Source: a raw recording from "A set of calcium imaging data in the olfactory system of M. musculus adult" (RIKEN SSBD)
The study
The authors use in vivo two-photon GCaMP imaging at several stages of the adult mouse olfactory system, from sensory neurons to mitral/tufted cells, to compare activity during nasal airflow (natural breathing, artificial sniffing or continuous flow) and during odors at several dilutions.

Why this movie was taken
It is one recording of that collection, listed as ongoing activity with no odor, in an anesthetized mouse. It shows olfactory sensory neuron (OSN) axon terminals in olfactory bulb glomeruli, expressing GCaMP3 (brighter when calcium rises). Both panels show the same 473 x 159 µm field (0.99 µm per pixel, enlarged 2x). Top: fluorescence in gray, lightly smoothed. Bottom: dF/F against the mean of the whole movie, after a 5 µm blur: black no change, red to yellow to white increases (+12, +32, +60% or more), blue to cyan decreases (-10, -20%). With this reference, blue means below the movie's mean, not necessarily inhibition, and steady activity does not stand out. Detector offset is not subtracted; motion and bleaching are not corrected. The 141 frames, 0.142 s apart, cover 9.9 to 29.8 s of a 120 s recording. Sniff times and airflow condition are not given.

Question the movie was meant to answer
Without a listed odor, does calcium in OSN terminals change over time, and if so, where and with what timing across glomeruli?

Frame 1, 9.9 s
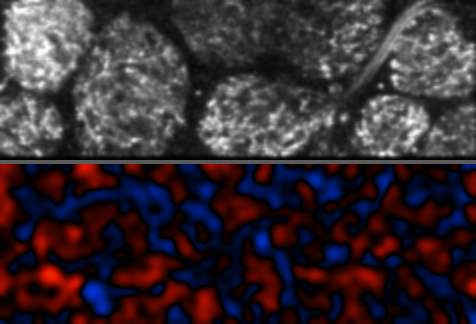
Each rounded territory here is a glomerulus, where axons of olfactory sensory neurons expressing, as known from other work, the same odorant receptor converge (PMC4111858) and release glutamate onto mitral, tufted and periglomerular cells. GCaMP3 sits in the sensory axons, so the glomeruli appear as dense, granular tangles of terminals and preterminal axons. The dark rims between them are probably unlabelled juxtaglomerular cell bodies, vessels and glia. A fascicle of sensory axons threads between glomeruli beside the upper right one, presumably heading for its target.

Spikes arriving from the nose open presynaptic calcium channels, so brightening would report terminal activation, smoothed over hundreds of milliseconds by the indicator. Without listed odor, such input could come from spontaneous receptor activity, airflow-driven mechanical responses of sensory neurons or trace odors; the recording asks whether it fluctuates, and whether glomeruli do so together.

In most glomeruli small rises and falls of comparable size cross borders and gaps, as expected largely from photon noise. The lower-left glomerulus stands out: about four fifths of its visible territory lies above its mean, by about 3.5% on average. One frame cannot show whether its axons are briefly more active. Differences in resting brightness may reflect indicator expression, axon density or depth, so they do not rank activity.

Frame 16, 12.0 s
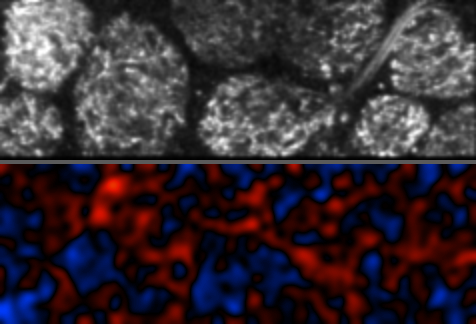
The sensory terminals stay within a few percent of their average calcium level for these two seconds, with two weak departures that cover whole glomeruli. The granular glomerulus beside the axon fascicle sits about 2% below its mean from 10.0 to 11.7 s, in all its quarters, and is back at its mean by 12.0 s; its axons may have become slightly more active. The compact glomerulus below the far-right one lies above its mean over more than four fifths of its territory at 10.9 to 11.2 s, by about 2.3%, and settles near its mean by 11.7 s. Axons sharing a receptor could produce both through small changes in firing, but each is only a little larger than the background flicker.

At 12.0 s the upper part of the large left glomerulus is raised while its lower left is below the mean, and the central lower glomerulus is below except at its tapering end. Such split changes, which do not build up over preceding frames, are more likely noise.

The lower-left glomerulus lost its rise of 9.9 s within a single frame, too fast for a sustained input. Quiet does not mean silence: sparse, unsynchronised spikes could fall below GCaMP3's detection limit, and steady firing would be absorbed into the mean.

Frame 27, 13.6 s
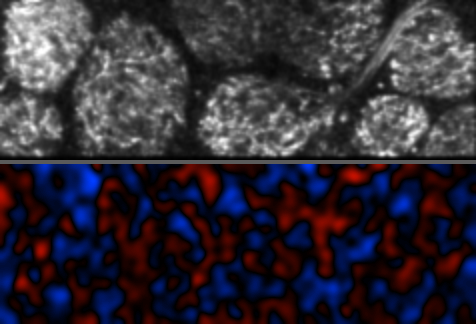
The sensory terminals still show no strong glomerular activation, although the large left glomerulus comes closest. From 12.5 to 12.9 s its upper half lies about 3% above its mean for four successive frames, while its lower left does not join; the glomerulus as a whole gains under 2%. Axons sharing one receptor would be expected to brighten across the territory, so this is at most a weak increase in firing in part of the neuropil, barely above the background flicker. The central lower glomerulus is also slightly raised at 12.5 and 12.7 s, so the change is not strictly private.

By 13.0 s the rise has shrunk to the upper left quarter, and by 13.3 s the rest of the glomerulus is below its mean. The tissue moves sideways by less than about 0.3 µm, too little to produce the rise, so noise or a local, short-lived change in a few axons is likelier. By 13.6 s only weak, mixed fluctuations remain there. A stronger recurrence in the same territory would be needed to count it as spontaneous or airflow-driven input.

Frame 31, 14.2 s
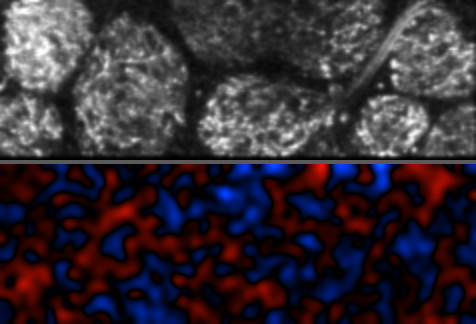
The axon terminals of the lower-left glomerulus brighten together, although weakly. The territory goes from slightly below its mean at 13.9 s to nearly 3% above it at 14.0 s and almost 4% at 14.2 s, when about four fifths of its visible neuropil is raised and every quarter takes part. Axons sharing a receptor could produce this through a small, common increase in firing. Sideways movement is too small to explain it, but a slight change in focus or blood flow is not excluded, and two frames do not yet show how long it lasts.

The dim upper glomerulus moves the other way, about 2.5% below its mean at 14.0 and 14.2 s, so the two do not share a timing. A pause in its own input is possible; below the mean need not be inhibition.

A patch at the tapering end of the central lower glomerulus, extending into the dim gap beside it, is raised at 13.7 s, breaks up at 13.9 s, returns at 14.0 s and is gone by 14.2 s. This on-off pattern suits noise better than terminal calcium. The large left glomerulus is raised only in parts, so its candidate event at 12.6 s gains no support.

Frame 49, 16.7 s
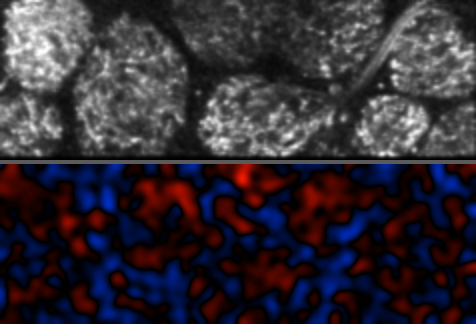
The weak rise in the lower-left glomerulus continues before fading: its terminals stay about 2% above their mean until 14.6 s, with two thirds to three quarters of the territory raised at 14.4 and 14.6 s, and return to the mean at 14.7 s. A rise of about 0.6 s confined to one glomerulus is what a brief increase in firing of axons sharing a receptor could give, though a small focus or blood-flow change there could also contribute. The dim upper glomerulus, low since 13.9 s, recovers by 14.9 s.

The tapering end of the central lower glomerulus makes a clear departure downward, with most of it 2 to 4% below its mean from 14.6 to 15.0 s and again at 15.3 and 15.7 s, while the body of that glomerulus stays near its mean. These terminals may belong to a separate axon group, but the region is small and noisy.

In the large left glomerulus the raised patch keeps changing place: lower left at 14.6 s, upper left at 15.0 s, then the upper right by 16.7 s. Common drive should raise its axons together, so noise fits better. At 15.9 s raised spots cross the terminal-poor gap, which also argues against glomerular input. No shared rhythm appears.

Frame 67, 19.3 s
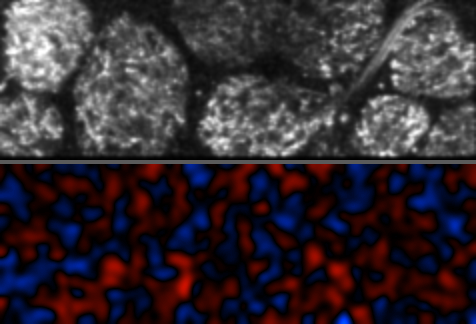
Two separate glomeruli rise weakly at nearly the same time. The dim upper glomerulus climbs to about 3.5% above its mean at 18.0 to 18.2 s, then declines gradually to about 1.5% by 18.9 s and reaches its mean at 19.0 s. The change is strongest in its left half and weakest at its upper right. The lower-left glomerulus is raised from 18.0 to 18.7 s, most broadly at 18.4 s, when nearly four fifths of its visible territory is about 3% above its mean, and it falls below the mean at 19.0 s. Rises of about three quarters of a second that respect glomerular territories suit a small burst of sensory input better than frame-to-frame photon noise, although focus or blood-flow changes remain possible.

The shared timing may be chance, because these two glomeruli moved in opposite directions at 14.2 s and the large glomerulus between them does not rise. It is therefore not evidence of a sniff-locked drive.

Elsewhere the strongest spots favour borders, at the right edge of the lower-left glomerulus and the adjoining gap at 17.6 s, and at the lower right margin of the large left glomerulus at 19.3 s. Axons driven through a shared receptor should not activate only along an edge, so noise is likelier there.

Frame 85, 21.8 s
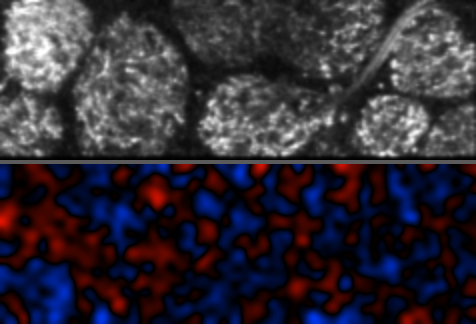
The sensory terminals of two adjoining glomeruli now change slowly and in opposite directions. The upper-left glomerulus rises above its mean at 21.0 s and stays there in every frame to 21.8 s. Its lower right leads, and by 21.5 to 21.7 s about three quarters of its neuropil is raised, by roughly 2%. The lower-left glomerulus falls, with about three quarters of its territory some 2% below its mean at 21.4, 21.5 and 21.8 s. Separate receptor inputs, one strengthening while the other slackens, could explain this. "Below the mean" might only mark a pause between more active periods and need not be inhibition. A laser or focus change common to the field would not obviously move neighbours in opposite directions, though a local shift or blood-flow change remains possible.

The granular glomerulus beside the fascicle is also intermittently 2 to 3% above its mean between 20.3 and 21.7 s, mostly in its upper neuropil. The dim upper glomerulus dips at 21.7 s. These timings differ, so no common sniff rhythm is evident.

In the large left glomerulus, a rise on the right at 19.7 s gives way by 20.6 s to a dip in its upper half, again without a whole-glomerulus response.

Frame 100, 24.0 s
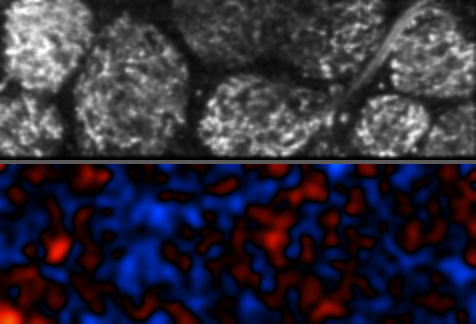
The upper-left and lower-left glomeruli show sustained, territory-wide changes in terminal signal, small in size but lasting seconds. The upper-left one has been above its mean in every frame since 21.0 s; it peaks near 2.7% at 22.3 s, with more than four fifths of its neuropil raised, and returns to its mean by about 23.7 s. The lower-left one reaches a low of about 3.5% below its mean at 22.1 s, throughout its territory, then climbs within half a second. From 22.6 to 24.0 s it stays above its mean in every frame, reaching about 3% at 23.3 s.

Axons sharing a receptor, firing slightly more or less for a second or more, could produce such changes, and the different timing of two neighbours fits separate inputs. Sideways movement is too small to cause them. A slow change in focus or blood flow confined to one territory is not excluded. The bright corner at the field edge at 24.0 s is noisier tissue and adds little.

The large left glomerulus falls below its mean in its upper half at 22.6 s and more widely at 24.0 s, with mixed patterns between. Weakly reduced sensory input is possible, but the lower left hardly joins. Its neighbours do not dip consistently with it, so no shared sniff rhythm emerges.

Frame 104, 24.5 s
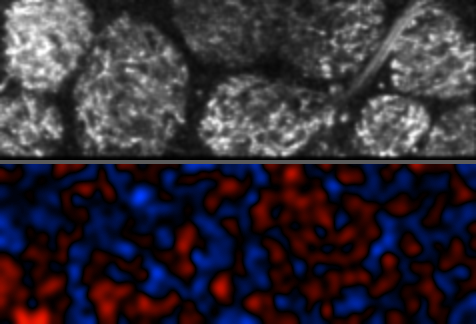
The lower-left glomerulus keeps its weak, sustained rise: it is above its mean in all frames from 24.0 to 24.5 s, and by 24.5 s about four fifths of its visible neuropil is raised, by some 3% on average. A modest increase in firing of axons sharing a receptor could hold this level, although the rise is strongest on its left side and a local focus or blood-flow change is not excluded.

Its neighbour, the upper-left glomerulus, has moved the other way. It is 1 to 2% below its mean from 24.1 to 24.5 s in all its quarters, so the two neighbours still vary independently.

The upper part of the large left glomerulus stays below its mean from 24.0 to 24.5 s while its lower half fluctuates. A pause in a shared receptor input should lower the whole territory, so this split is only a weak candidate. At 24.4 s a raised band crosses that glomerulus and the gaps on both sides, then breaks up by 24.5 s, too brief and too indifferent to borders for terminal calcium. The granular glomerulus beside the fascicle has scattered raised patches but gains less than 1% as a whole.

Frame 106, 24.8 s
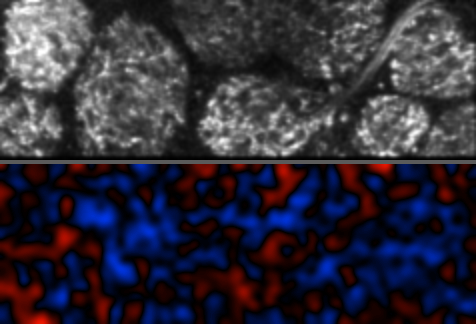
The lower-left glomerulus remains weakly raised, about 1% above its mean at 24.7 and 24.8 s, mainly in its lower half, so its slow elevation is thinning but has not ended. Sideways movement of the tissue is too small to hold it up, and a modest continuing input is possible.

The large left glomerulus lies below its mean through much of its upper and middle neuropil at 24.8 s, by about 2% overall. Its upper right was slightly raised at 24.7 s while its lower half dipped, so the apparent slow depression there was not continuous, which weakens both a sustained pause in firing and a steady focus shift.

The glomerulus on the far side of the fascicle also dips by about 2% at 24.8 s, over most of its territory, but the dip crosses the gap into the small one below and lasts a single frame so far. The granular glomerulus beside the fascicle, partly raised at 24.5 s, is mixed at 24.7 and 24.8 s. It never gained as a unit, so its candidate rise is better read as noise than as a burst of sensory input.

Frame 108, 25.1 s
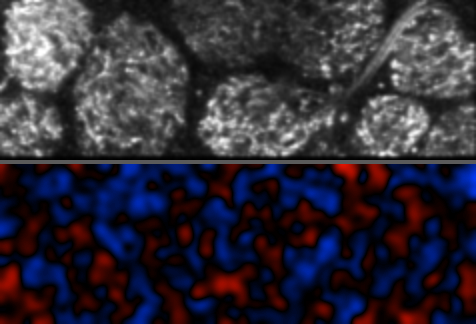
The large left glomerulus continues a weak dip. Much of its upper and middle neuropil stays below its mean from 24.8 to 25.0 s, by up to 2% for the whole territory, but by 25.1 s the dip is confined mostly to the upper part and left side. Slackened firing in axons sharing a receptor could produce this, with GCaMP3 lingering between frames. However, the lower left never joins, and at 25.1 s the dip reaches the gap above and the upper-left glomerulus. A local change in focus or blood flow is therefore as likely; sideways movement is too small.

The lower-left glomerulus stays about 1% above its mean in every frame, extending its slow rise.

The central lower glomerulus keeps a small raised patch in its lower left neuropil over all three frames, while its tapering end is lowered at 24.8 and 25.1 s. A few more active axons could give such a local rise, but shared receptor drive should spread further.

The glomerulus beyond the fascicle lost its dip by 25.0 s and is partly raised at 25.1 s, too fast to support a lasting pause in input.

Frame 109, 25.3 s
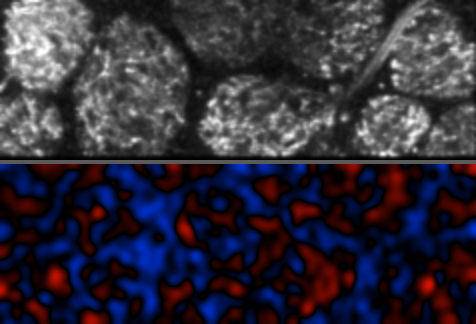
The large left glomerulus stays weakly depressed, about 2.6% below its mean overall. Its dip now runs through the upper right, the centre and part of the lower neuropil, where a raised patch at 25.1 s has largely gone. This spread into the lower part fits a slackening of firing in axons sharing a receptor slightly better than before. However, raised patches remain on the left and lower right, and the lowered area keeps moving within the glomerulus, so noise is not excluded.

The tapering end of the central lower glomerulus switches from mostly below its mean to clearly raised, by about 4%. GCaMP3 responds slowly to small calcium steps, with onset constants of 250 ms or more reported (PMC4429559), so a full reversal in one frame suits noise in this small region better than input. The rise also spills into the terminal-poor gap below and leaves the rest of the glomerulus mixed. It would need to outlast the next few frames. The lower-left glomerulus remains slightly above its mean.

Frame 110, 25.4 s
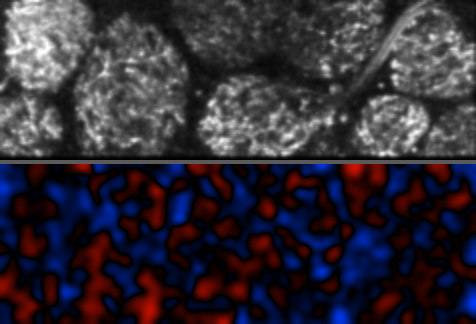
The brief rise at the tapering end of the central lower glomerulus fails its test. That end was clearly raised at 25.3 s but is mixed and partly below its mean one frame later. GCaMP3 should keep part of a real signal for longer than that, so noise is likelier.

The large left glomerulus also loses its broad dip and is slightly above its mean overall. Much of its lower neuropil is now raised, while parts of the upper left and centre stay lowered. Renewed firing in axons sharing a receptor should lift the territory more evenly, so this patchwork weakens the idea, slightly favoured at 25.3 s, that their input had slackened.

The lower-left glomerulus is still about 1.5% above its mean, as in every frame since 22.6 s. Nearly three seconds of elevation in one territory is hard to ascribe to frame noise; a small, sustained input to its axons could explain it, as could a slow local change in focus or blood flow. The central lower glomerulus again has raised spots in its lower left neuropil. A few more active axons could produce these, but they remain local and weak.

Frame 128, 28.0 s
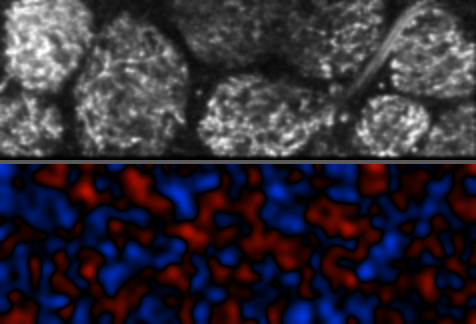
The lower-left glomerulus loses its raised signal and falls as a unit. It returns to its mean at 25.5 s, is about 4% below it by 25.9 to 26.0 s, with more than four fifths of its territory lowered, and stays below in every frame to 28.0 s, deepening again at 26.8 to 27.0 s. All its quarters take part. A fall in sensory input to axons sharing a receptor, after some three seconds of slightly higher firing, could produce this; it need not be inhibition. Sideways movement is too small to explain it, but a local focus or blood-flow change is not excluded.

The granular glomerulus beside the fascicle does the opposite, rising 1 to 3% above its mean from 25.7 to 26.8 s, most strongly in its upper right neuropil and the field edge. The dim upper glomerulus is weakly raised from 25.9 to about 27.1 s, then falls back and is slightly below its mean by 27.6 s. The upper-left glomerulus drifts about 1% below its mean near 27.5 s. These differing courses argue against a drive common to all glomeruli.

The large left glomerulus dips through parts of its neuropil at 26.7 and 27.5 s, but its left neuropil carries a raised spot at 27.1 s, so this is not a steady pause in input.

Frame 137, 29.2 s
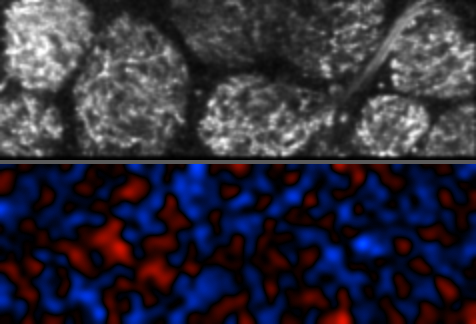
The dim upper glomerulus now dips, lying below its mean in nearly every frame from 28.4 to 29.2 s. The fall averages about 2% and reaches about 3% at 29.2 s, when roughly seven tenths of the territory is lowered; its upper right hardly joins. Weaker sensory input to its axons could lower it, but the dip also reaches the adjoining gap at its left, so a local focus or blood-flow change is possible.

The lower-left glomerulus has returned to around its mean, with mixed frames on both sides of it, so its long dip is over.

In the central lower glomerulus, raised patches occupy parts of the left and middle neuropil at 28.7 s and persist through 28.9 s, but the whole gains no more than 1% and is mixed by 29.2 s. Its tapering end is meanwhile below its mean almost throughout at 28.4 and 28.8 s. In the large left glomerulus, the upper left-central neuropil is raised most strongly at 29.2 s while other parts are lowered. A few axons may be more active in each, but noise is likelier, and neither shows drive shared by the whole glomerulus.

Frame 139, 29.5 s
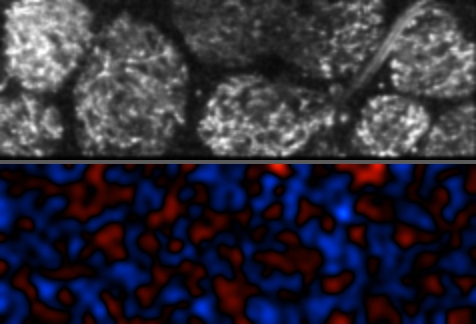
The dim upper glomerulus reaches its lowest level of this recording stretch at 29.4 s, about 3.5% below its mean with three quarters of its territory lowered, and is partly recovered at 29.5 s. Reduced input to its axons is possible, though the change is small and its upper right takes little part.

The left-central rise in the large left glomerulus gains no support. It shrinks to small spots by 29.4 s, when much of the surrounding neuropil is below its mean, then partly returns at 29.5 s. GCaMP3 should decay more smoothly after a burst in those axons. The rise at that glomerulus's upper right margin at 29.4 s is also mostly gone a frame later, so noise is likelier for both.

The central lower glomerulus gains raised patches in its lower left and right-middle neuropil by 29.5 s, but they are separated by lowered tissue. At 29.4 s, its raised band crossed the tapering end into the terminal-poor gap. A few axons may be more active, but shared receptor drive is not evident. The granular glomerulus beside the fascicle is likewise split, raised at its upper edge and lowered below. No common timing links these glomeruli.

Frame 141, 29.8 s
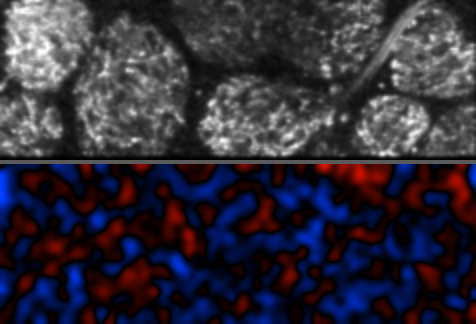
The sensory terminals end this stretch without a strong glomerular activation. In the granular glomerulus beside the fascicle the upper right neuropil stays raised from 29.5 to 29.8 s and widens slightly, but the other parts are at or below their mean and the glomerulus as a whole gains less than 1%. A small input to some axons is possible; the rise hugs the field edge, where the signal is noisiest.

In the large left glomerulus, the lower middle neuropil goes from partly lowered at 29.7 s to raised at 29.8 s, while the whole stays near its mean. The movie ends before this can be tested. The raised patches in the central lower glomerulus do not persist together.

Over these 20 s, individual frames are dominated by noise, but averaged over whole territories some glomeruli drift by 2 to 4%. The upper-left and lower-left ones do so most coherently, for about 0.6 s to three seconds at a time and each on its own schedule. Weak, receptor-specific input could cause this; local focus or blood-flow changes could too. No timing shared across glomeruli is visible, and sniff times would be needed to test coupling to breathing.

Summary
Sensory axons from the nose converge on glomeruli, where, as known from other work, those sharing an odorant receptor (PMC4111858) release glutamate onto mitral, tufted and periglomerular cells. Arriving spikes open presynaptic calcium channels, and GCaMP3 in the terminals should report this as a territory-wide rise, smoothed over a few hundred milliseconds.

From 9.9 to 29.8 s, no glomerulus showed a strong event, and single frames were dominated by weak patches that crossed borders and terminal-poor gaps. Averaged over whole territories, however, some glomeruli changed by 2 to 4% for about 0.6 s to three seconds. The lower-left one rose at 14.0 to 14.6 s and 18.0 to 18.7 s, dipped at 21.4 to 22.4 s, stayed raised from 22.6 to 25.4 s, then fell below its mean from 25.7 to 28.0 s. The upper-left one was raised from 21.0 to 23.5 s. The dim upper glomerulus rose near 18.2 s and dipped near 29.4 s, and the granular one beside the fascicle rose near 26.4 s, both less evenly. Sideways movement stayed within about 0.3 µm, too little to cause these changes. Weak input to axons sharing a receptor could, but slow local changes in focus or blood flow are not excluded.

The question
Calcium signal in the terminals probably does change, weakly and slowly, in a few glomeruli. The best evidence is in the upper-left and lower-left ones, whose separate halves rise and fall together and whose changes stay largely within their borders. Their timing is independent: at 21.5 to 22.1 s one was raised while its neighbour was lowered. No time course common to all glomeruli emerged.

The movie argues against strong calcium events filling whole glomeruli. A 5% rise with GCaMP3-like decay would have stood out, whereas one of 2% could often be missed. It does not show that the other sensory neurons are silent: sparse spikes could hide in noise, and steady firing is absorbed into the mean.

No fast rhythm (about 1 to 3.5 Hz) stands out. That does not exclude coupling to breathing: in another study of anesthetized mice, using the more sensitive GCaMP6f, about 90% of glomeruli were sniff-locked once many sniffs were averaged (PMC7378796). Here sniff times and airflow condition are not given.

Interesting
1. Labelled axons leave dark pockets within glomeruli, clearest in the central lower one. These could be domains of unlabelled dendrites, or vessels and glia. I am sure of the pockets, not their content; a dendritic marker with vessel and glial labels, or electron microscopy, would test this.

2. The dim upper glomerulus and the granular territory beside it differ in brightness and texture without a clear dark gap between them. They could be two receptor-specific glomeruli in contact, or one unevenly labelled or cut at different depths. Their slow fluctuations are uncorrelated here, which weakly favours two. I am unsure; a z-stack and receptor-specific axon labelling or odor mapping would help.

3. An axon fascicle skirts the far-right glomerulus, and small bright spots lie near its lower end and the central glomerulus's tapering tip. The fascicle probably passes toward a target at another depth; the spots may be axons cut across or stray boutons. The arrangement is clear, the connections are not; sparse axon tracing with a presynaptic marker would test them.

